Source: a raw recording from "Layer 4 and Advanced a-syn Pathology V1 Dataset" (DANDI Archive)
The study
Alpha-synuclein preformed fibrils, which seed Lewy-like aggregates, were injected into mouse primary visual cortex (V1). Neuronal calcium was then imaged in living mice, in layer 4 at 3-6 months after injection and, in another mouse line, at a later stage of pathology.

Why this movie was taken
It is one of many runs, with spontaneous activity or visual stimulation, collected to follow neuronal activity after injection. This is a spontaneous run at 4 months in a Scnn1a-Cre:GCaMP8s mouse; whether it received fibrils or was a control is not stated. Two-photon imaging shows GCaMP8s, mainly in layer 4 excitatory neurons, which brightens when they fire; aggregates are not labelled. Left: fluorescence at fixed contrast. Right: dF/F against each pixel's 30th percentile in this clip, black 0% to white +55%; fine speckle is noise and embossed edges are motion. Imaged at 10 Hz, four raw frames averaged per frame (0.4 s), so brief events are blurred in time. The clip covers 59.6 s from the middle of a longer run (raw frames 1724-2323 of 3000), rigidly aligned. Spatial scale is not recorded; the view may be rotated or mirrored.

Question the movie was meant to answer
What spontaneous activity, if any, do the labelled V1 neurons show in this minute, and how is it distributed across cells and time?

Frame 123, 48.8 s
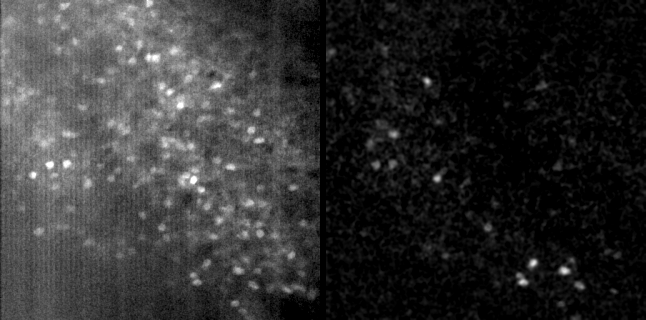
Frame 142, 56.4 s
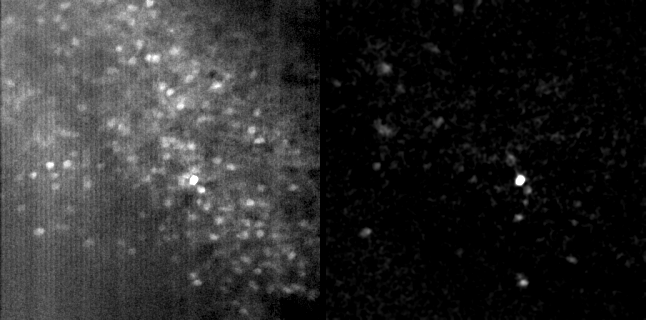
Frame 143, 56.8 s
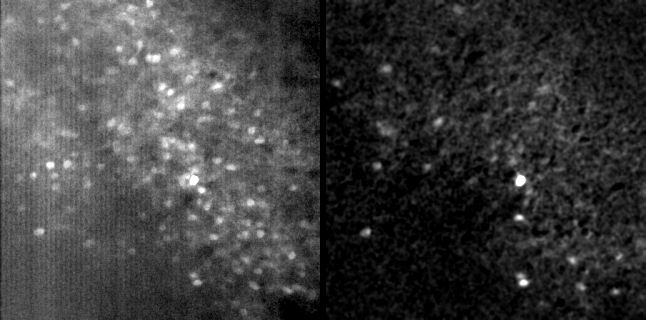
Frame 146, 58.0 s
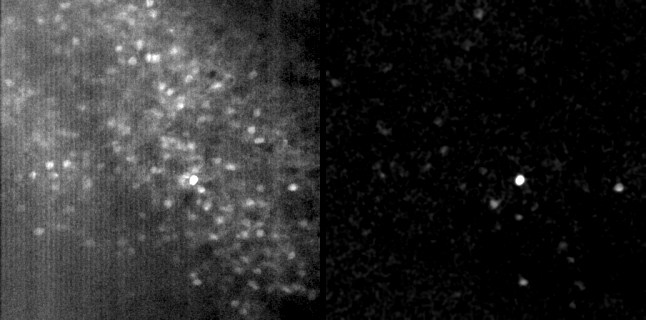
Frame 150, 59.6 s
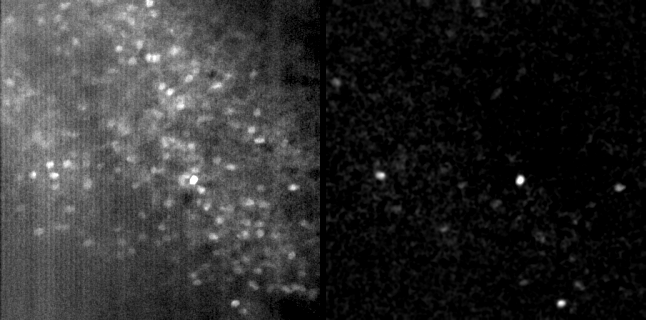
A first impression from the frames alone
Ordered recruitment climbs toward the central neuron, which then stays active for more than four seconds. Seen in frames and notes: the lowest spot starts at about 53.6 s, the middle at 54.4 s, the nearest at 54.8-55.2 s and the central cell at 55.2 s. The partners dim while the central cell stays saturated to the clip end, and the lowest spot rebounds at 56.8 s. The first two steps precede the tissue shift at 55.2 s. The total delay of about 1.6 s is far slower than a single synaptic relay. Inference: gradual build-up in a local recurrent group, staggered common drive, or slow disinhibition could end in persistent firing of one member. It happened once, so chance ordering is possible.

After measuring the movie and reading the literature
Neighbours brightened before one cell, once only
Three brain cells brightened during the two seconds before a very bright neighbour began a burst lasting over four seconds, but this happened before only 1 of its 8 bursts, and the order of the first three depends on how the start is defined.

Two tests that would settle the claim cannot be run: unaveraged 10 Hz onset times and the full 300 s run. The test that can be run, repetition within the clip, came out against it. The central cell has 8 events, and the proposed low-middle-nearest-centre sequence precedes 1.

What is seen. Late in the clip three cells below the brightest one are elevated, and the brightest then jumps at 55.2 s and stays up until the clip ends, at least 4.4 s. It is last by every measure used. Its apparent plateau is partly the display ceiling: unclipped rim pixels show it falling from about 100% to 67% in the last two seconds. Long bursts are common, in 8 of 75 active cells here and 9 to 19 cells in each of four other movies.

The order of the partners is ambiguous. At a fixed 20-25% brightness level, close to what the reader saw, the claimed order holds in 96% of noise resamples. Measured against each cell's own peak it holds in 0-6%, and the first rises of low and middle share a frame, one frame after a first step in the nearest. The low cell gains at fixed levels because it had been active since 45 s and had only dipped.

Against recruitment, the centre reached the ceiling at 6.8-8.0 s with the low cell near zero, and none of three earlier low-cell events was followed by the middle cell above 10%. In favour, one was followed by the nearest cell and a weak 12% central rise, and nearest and centre correlate at 0.35 before this episode. Big events also cluster slightly above chance.

My chain counts carry little weight. A positive control showed that a single real sequence would not alter the totals and that the inward-outward contrast fails for short chains.

Processing. Four-frame averaging blurs steps of 0.3-0.6 s among low, middle and nearest, so it could create or hide their order; rolling clips and the 30th-percentile baseline set apparent onset at a fixed threshold; the clip end hides the burst's full length. The 56.8 s rebound sits in a blurred, field-wide brightening, with some local excess remaining. None of these could create the central burst itself.

Best reading, inferred: overlapping spontaneous activity with some local shared drive. Co-active groups and sequences in visual cortex are already described; a single unrepeated case in these four cells adds little. Cause is untested and fibril status unknown, so nothing here bears on pathology. The record reports none of it.

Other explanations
1. Staggered common input (arousal, whisking, visual) driving all four: about 12%. For: low, mid and the side cell (260,246) correlate pairwise at 0.76-0.92 in the last 22 frames; field brightens around 55.2 and 56.8 s. Against: the same pair, low-mid, is uncorrelated earlier; behaviour is not recorded, so untested.
2. Local recurrent build-up ending in the central burst: about 6%. For: neighbours rise up to 2 s earlier, fixed-level order 96%, near-centre correlation and a partial repeat at 45-46 s. Against: 1 of 8 central events, and low events do not predict the centre.
3. Slow disinhibition: about 1%; untested, no inhibitory cells labelled.
4. Motion, focus or display artefact for the whole event: about 1%. For: frame 139, where the centre steps up, has a mean-image correlation at the 4th percentile, and frame 143 at the 5th. Against: partners rise in frames 134-138 and the centre stays up in sharp frames. It plausibly contributes to the 56.8 s rebound and to peak sizes in frames 138-139.
5. Light from the central cell contaminating its neighbour (190,201), which steps in the same frame 139: possible, untested; it cannot explain mid or low.

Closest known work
Nearest, opened: PMC8376248, two-photon imaging of visual cortex layer 2/3 finds spontaneous co-active ensembles above shuffle, and temporal sequences persisting across days by seqNMF. Same: spontaneous co-active and sequential groups in visual cortex. Different: layer 2/3, no fibrils, repeated groups. Left as new: only a single unrepeated example among layer 4 labelled cells, with no established order.
PMC3689151, opened: sequences in hippocampal slice cultures at 500 frames/s, overrepresented against surrogates, participants not spatially organised. Same: ordered firing tested against chance. Different: hippocampus ex vivo, repeats required, millisecond scale.
PMC8643497, opened: raised spontaneous activity and synchrony in layer 2/3 somatosensory cortex 9 months after striatal fibrils. Same: fibril model. Different: population measures, no ordered recruitment.
PMC10060165, opened: jGCaMP8 kinetics; half-decay about 0.2 s for jGCaMP8s in the fly assay. The mouse in-vivo value was not read.
PMC10774145: keyword opening returned no match; abstract only.

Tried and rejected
Tests the claim needs:
(a) Onset order, done: result depends on definition.
(b) Repetition at other central and low events, done: came out against (0 of 7; 0 of 3 with the full order, one partial).
(c) 10 Hz deconvolution: cannot be run, only 0.4 s averages are available; the leaky derivative at 0.4 s is a weak substitute.
(d) Whole 300 s run: cannot be run, only 59.6 s supplied.
(e) Causal stimulation or recording: cannot be run.

Generic chain counts weakened after a positive control. With injected sequences the detector recovered 47-73% of them, but inward and outward two-precursor counts stayed equal even with 20 injected (122.1 vs 122.0), so that contrast is uninformative and I withdraw it. Three-precursor counts separate clearly only at about 10 or more injected (14.6 vs 10.7); one injected sequence is not detectable in the total (4.1 vs 2.9, against 3 vs 2 in the real clip). The counts argue only against frequent chains. The detector also registers no low onset near frame 134, because low was still elevated, so it never tested the reported chain itself.
In other movies, chain counts exceed position shuffle in other6 and other2 (main threshold) but not in other4 or other3: co-activity clusters in space; direction is unresolved.
First onset script failed, rerun as 21. Left-panel trace of the centre rejected as clipped. Searches 12, 18, 24, 25, 28, 29 gave no matching report.

